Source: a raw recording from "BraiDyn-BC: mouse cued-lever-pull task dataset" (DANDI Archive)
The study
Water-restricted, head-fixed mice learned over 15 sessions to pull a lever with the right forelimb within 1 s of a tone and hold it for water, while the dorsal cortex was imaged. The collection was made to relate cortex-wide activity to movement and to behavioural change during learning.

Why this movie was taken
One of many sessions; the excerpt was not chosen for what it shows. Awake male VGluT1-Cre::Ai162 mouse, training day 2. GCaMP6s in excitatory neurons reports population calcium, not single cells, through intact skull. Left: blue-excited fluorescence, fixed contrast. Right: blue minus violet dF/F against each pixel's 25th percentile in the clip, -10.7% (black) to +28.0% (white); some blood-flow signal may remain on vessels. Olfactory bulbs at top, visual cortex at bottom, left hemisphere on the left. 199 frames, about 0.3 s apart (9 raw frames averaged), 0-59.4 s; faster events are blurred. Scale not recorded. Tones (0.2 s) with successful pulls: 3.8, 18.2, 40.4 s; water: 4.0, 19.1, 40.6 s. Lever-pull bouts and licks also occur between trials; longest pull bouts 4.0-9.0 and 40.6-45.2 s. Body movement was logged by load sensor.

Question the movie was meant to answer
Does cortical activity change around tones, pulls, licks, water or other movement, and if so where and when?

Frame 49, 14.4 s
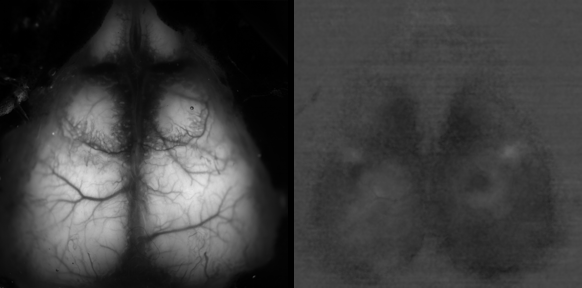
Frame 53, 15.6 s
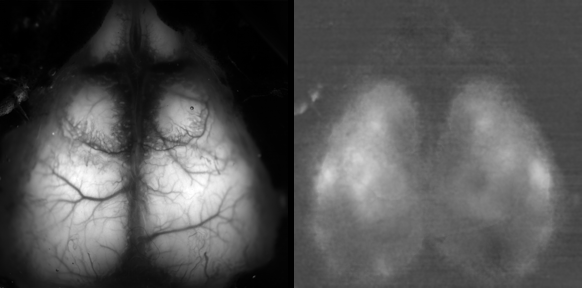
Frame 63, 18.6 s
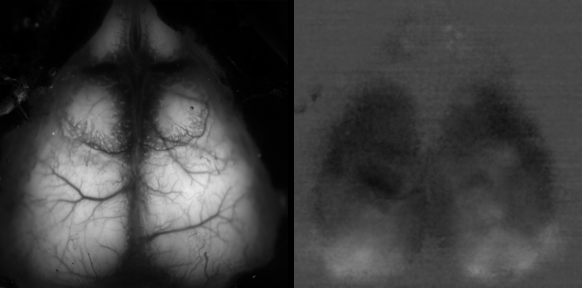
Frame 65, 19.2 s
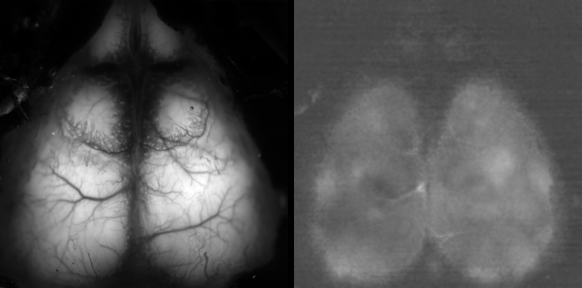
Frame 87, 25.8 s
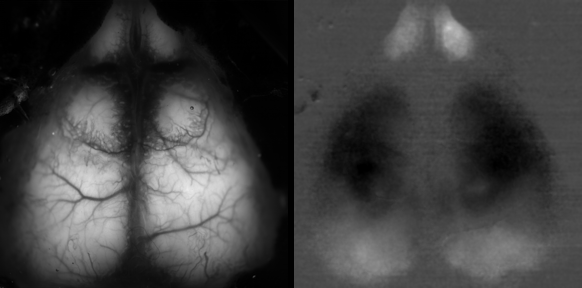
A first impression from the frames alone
A fixed core inside the right central field switches polarity relative to its surrounding ring. Seen: a small core is lower than its surrounding ring at 14.4, 15.0, 16.8 and 57.6 s. At what appears by eye to be the same place, it is less suppressed than its surroundings at 25.8 s and a local maximum at 23.7, 37.2 and 52.5 s. The change of sign argues against a fixed optical shadow. Inference: the core may be one body-part map, such as hindlimb or trunk, driven separately from its neighbours, or a site of surround inhibition whose balance shifts with posture.

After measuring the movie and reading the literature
A small cortical patch partly independent of its neighbours
In one recording of a mouse pulling a lever, a small patch of cortex, possibly the hindlimb map, is sometimes less and sometimes more active than the tissue around it, as expected if neighbouring body-part maps follow partly different movements.

Which body part drives this patch, and by what mechanism, was not tested: no touch map, limb video or raw violet channel could be used.

Seen: a small patch in the right central cortex switches from less to more active than its surroundings. It has the stated sign, and lies beyond all four sectors of its ring, at 7 of the 8 named times: 2.1 to 3.1 dF/F points below at 14.4-16.8 s, 2.3 to 3.5 above at 23.7, 25.8, 37.2 and 52.5 s. Noise is about 0.44. The longest dark and bright epochs are centred within about 4 px. At 57.6 s the dark mark is a crescent about 10 px medial. The left brightens but has no comparable dark phase.

It is not a fixed shadow or one gain difference: the core is 6.3 with the ring at 9.3, yet 10.1 with the ring at 7.3. Motion is at most 0.05 px, and other baselines keep the signs. Blood-flow correction matters more: blue light alone keeps about 40% of the dark phase, though it still moves by about 3 points between epochs; clipping limits this check.

'Polarity' overstates it. Core and ring share 96.6% of variance with slope 1.02 and no lag. Nearly half of control positions also go more than 1 point both ways. Yet with the global signal removed this core is less tied to its ring (0.87) than 98% of control sites (median 0.97). The best-supported reading is a limb territory moving mostly with its neighbours and partly alone. Its position suggests hindlimb; that is inference. Surround inhibition has no positive support, but the correlation cannot exclude it.

Several results count against a simple movement story. The excess rises with pulls here, but 9.5% of control sites do as much. It rises in 4 of 5 other movies, but only 2 of 5 once gain is removed. Pulls at 11.9 and 19.1 s find the core low, and the difference ignores 2 s load readings (r=0.10). The mirror partner is ordinary here, and the other movies show no unusual independence. The long dark epoch is a single event, absent in this mouse's two other sessions.

The source paper averages by atlas area; its Fig. 7c caption may cover the bright phase, but I found no core-ring comparison in the passages read. Separable limb territories are known (PMC7179949), as is limb cortex in lever pulling (PMC9671502). What remains new is one patch's sign switch in one session.

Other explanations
Surround inhibition with a shifting balance: about 8%. No positive evidence. The positive core-ring correlation argues only weakly against it, because control sites show 0.97 as well and scattered light links neighbouring pixels.
Residual blood-flow correction as the main cause: about 12%. For: blue alone keeps only about 40% of the dark phase. Against: blue alone still moves by about 3 points between the two epochs, and the implied violet maps show no vessel-shaped core.
Fixed shadow, vessel or pure gain difference: about 2%. Core is 6.3 with ring 9.3 at 16.8 s, but 10.1 with ring 7.3 at 52.5 s, which no single gain gives.
Core lagging the ring: about 3%. Correlation peaks at zero lag; difference against ring slope r=-0.08, at 0.3 s resolution.
Ordinary variation: not exclusive of the main reading. 48% of 300 control positions also exceed 1 point in both signs for at least 10 frames; this core is in the top 1% for residual SD and top 6% for difference SD, but it was picked because it looked striking.
Projection, averaging or excerpt: 9-frame averaging can blur faster events but not reverse a difference lasting 4-7 s. The per-pixel baseline could move the zero; alternatives did not change the 7 signs. The 60 s excerpt means the long dark epoch is a single event. The blue-minus-violet step contributes, as above.

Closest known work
Nearest: PMC7179949 (opened, passages), LocaNMF, splits widefield activity into components within atlas areas, including lower- and upper-limb somatosensory regions, with more than one component in regions. Same: limb regions and subregions have separable time courses. Left as new: only the single-session sign switch of one patch against its ring.
PMC9671502 (opened, passages): widefield calcium in lever-pulling mice; somatosensory-limb cortex generally most informative about upcoming pulls. Differs: decoding by area.
PMC7026117 (opened, passages): spontaneous activity matching forelimb, hindlimb and whisker templates. Differs: voltage dye, mainly anaesthetised, no task.
PMC5328594 (opened, passages): hindlimb, forelimb, barrel and trunk S1 as separate sites in GCaMP maps. Differs: spike-triggered maps.
PMC11136495 (opened, passages): in an example session, movement- and arousal-correlated neurons concentrate in motor and limb areas. Differs: two-photon cells.
PMC3389675 (not opened, search result only): surround-suppression review, relevant to the rival.

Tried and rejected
Single-gain model; lagged-ring model (R2 only 0.966 to 0.970); load-bin relation (r=0.10); motion; blue-only and implied violet maps; left-right comparison at three centres; alternative baselines; control sites for size, pull effect, independence and mirror partner.
Dropped from my first draft after a check: the two-sided partner as evidence (ordinary in this movie), positive core-ring correlation as strong evidence against inhibition, and pull-related excess as a repeat in most movies independent of gain. In the two other mice with a clear raw pull effect, choosing the site in one half and testing in the other keeps it (1.7-2.2); in rec_16131015 it does not (+0.59, -0.21).
Searches for hindlimb surround inhibition found no direct match.

